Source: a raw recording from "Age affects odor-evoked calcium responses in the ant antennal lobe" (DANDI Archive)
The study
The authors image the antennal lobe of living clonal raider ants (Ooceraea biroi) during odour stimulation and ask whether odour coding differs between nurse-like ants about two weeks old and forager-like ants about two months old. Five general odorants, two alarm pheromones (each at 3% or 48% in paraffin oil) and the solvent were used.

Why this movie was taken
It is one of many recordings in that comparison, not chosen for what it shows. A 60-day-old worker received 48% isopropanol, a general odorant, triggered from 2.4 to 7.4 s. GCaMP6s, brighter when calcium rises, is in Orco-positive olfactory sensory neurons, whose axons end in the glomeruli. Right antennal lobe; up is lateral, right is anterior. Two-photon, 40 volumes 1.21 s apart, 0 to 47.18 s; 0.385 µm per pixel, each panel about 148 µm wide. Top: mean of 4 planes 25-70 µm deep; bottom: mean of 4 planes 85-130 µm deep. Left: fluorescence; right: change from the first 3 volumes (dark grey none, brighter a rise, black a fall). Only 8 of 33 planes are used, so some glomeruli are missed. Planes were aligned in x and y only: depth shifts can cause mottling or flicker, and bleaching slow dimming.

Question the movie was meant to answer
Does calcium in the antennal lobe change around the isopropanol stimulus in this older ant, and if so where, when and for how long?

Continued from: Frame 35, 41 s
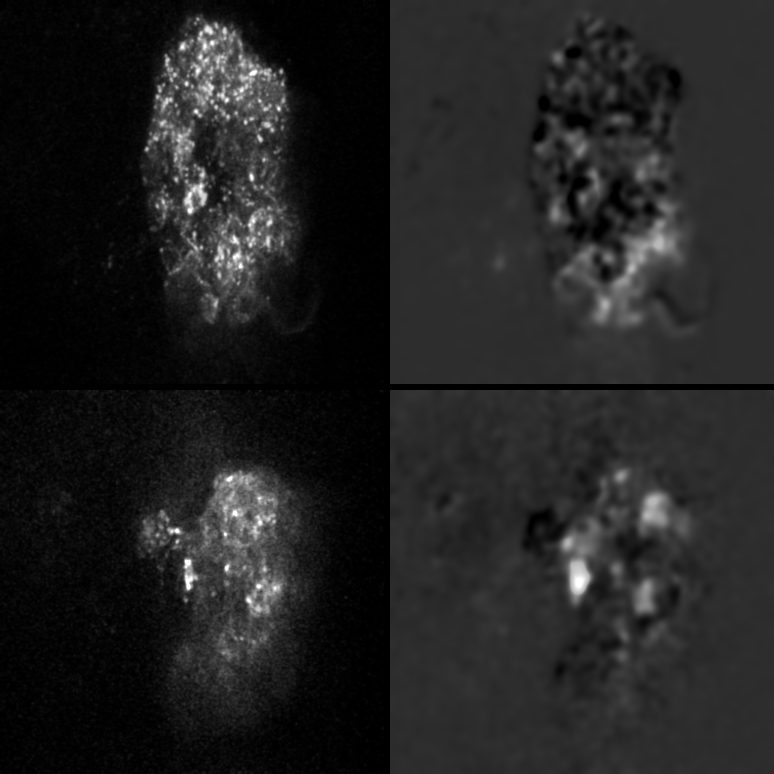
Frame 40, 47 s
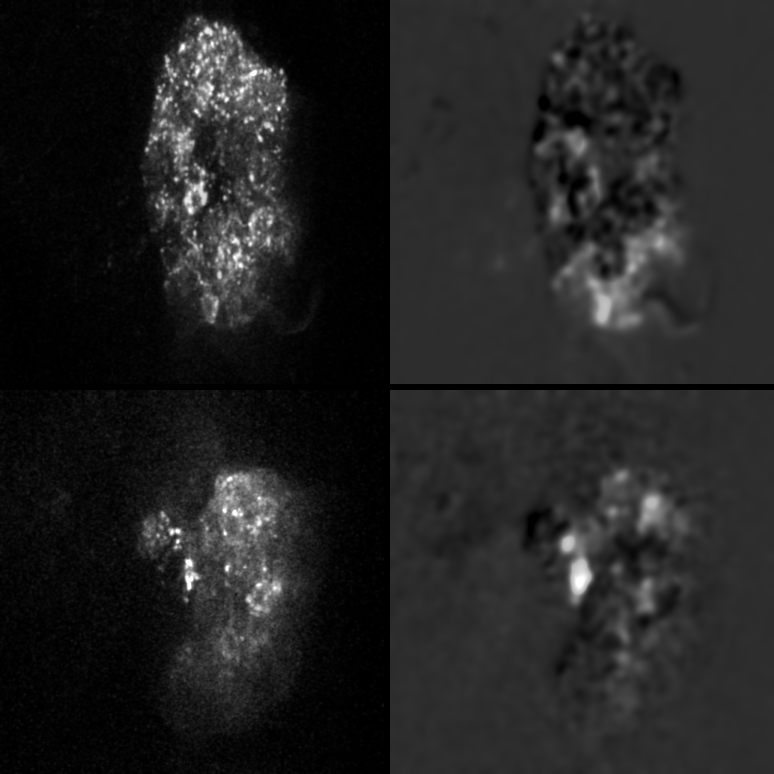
The recording ends with the lobe still moving but its isopropanol response long over. The shallow lateral glomerulus, which rose by about 30% during the odour and then faded smoothly, stays within a few per cent of baseline while tissue around it keeps shifting. The medial tip loses its rise at 42 s, regains it by 45 s, loses it at 46 s and is brightest at 47 s, with small glomerular outlines sharpening each time. Repeated swings within 1.2 s fit tissue crossing the focal plane better than GCaMP6s clearing and refilling. The shallow falls are deepest at 44 s, when the tip is dim, and milder at 47 s, which weakens the gain-and-loss pairing and lateral inhibition that I considered at 41 s.

Deeper, the strand's lateral bead returns by 45 s and stays through the tip's loss at 46 s, supporting uneven deformation. The anterior-lateral patch narrows and weakens modestly from 45 s, but remains raised 40 s after the odour command ended. Prolonged receptor-neuron input there cannot be excluded, since it appeared near 6 s, but without a decay a lasting depth offset is likelier. Solvent trials would still be needed to show how much of the lateral response belongs to isopropanol and how much to airflow.

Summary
In this ant's right antennal lobe, the axon terminals of Orco-positive sensory neurons deliver odour input to glomeruli, and GCaMP6s reports calcium entering them. At 0 s the terminals form dense shallow puncta, medial glomeruli with bright rims, and a separate deep posterior glomerulus.

A shallow lateral glomerulus, about 10 µm across, brightened from 4 to 5 s, peaked near 30% at 7 s, then faded smoothly with a time constant of about 12 s. A smaller posterior-lateral territory rose by about as much. Fine fibres and a faint structure posterior to the lobe also brightened and returned to baseline by about 15 to 17 s; their identity is unknown.

The brain shifted as the odour began and then moved in jumps until 47 s. The anterior-medial edge, medial tip and shallow falls changed with outlines, so these mainly report movement. A deep anterior-lateral patch rose from about 6 s, reached a plateau by 10 s and stayed raised. The strand beside the separate glomerulus, probably axons, was patchily bright from 5 s and strongly so from 17 s. The movie shows no clear spread of activity or inhibition between glomeruli.

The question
Yes: calcium very probably rises around the isopropanol stimulus, most clearly in the shallow lateral glomerulus. It was about 20% up at 5 s, 30% at 7 s, 12% at 18 s, 7% at 24 s and at baseline by about 34 s. Movement does not explain this: when the lobe returned to a similar position at 24 to 29 s, the glomerulus was only about 5% up, and it ignored the jumps at 18 and 27 s. In a second isopropanol recording from this ant the same territory rose by about 40% and faded slowly; with 3-hexanone it did not rise. The posterior-lateral territory rose and faded in both isopropanol recordings, with moderate confidence. The deep anterior-lateral patch is weaker evidence: it outlasts the command by 40 s without decay, and in the second recording it had not risen by 8 s. No solvent trial was compared, and weak or unsampled responses remain possible.

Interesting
1. The lateral glomerulus's signal outlasts the 5 s command by more than 20 s, longer than GCaMP6s clearance alone should allow. Lingering odour, continued receptor firing or calcium released from internal stores could prolong it; I cannot rank these. Measuring odour at the antenna while recording receptor-neuron spikes would separate them.

2. Brain displacement becomes obvious between 2 and 5 s, close to odour onset. It also began near 5 s in the second isopropanol recording but not with 3-hexanone. Odour or airflow might trigger muscle or gut movement, but two trials could coincide by chance; confidence in a link is low. Filming the antennae and mouthparts during odour, solvent and no-stimulus trials would test it.

3. The strand beside the separate posterior glomerulus ends much brighter than it began. This could be axons refocused by slow tissue deformation, or lasting calcium elevation in them. I favour refocusing, with moderate confidence. A calcium-insensitive red marker in the same neurons, with registration in depth, would separate these.

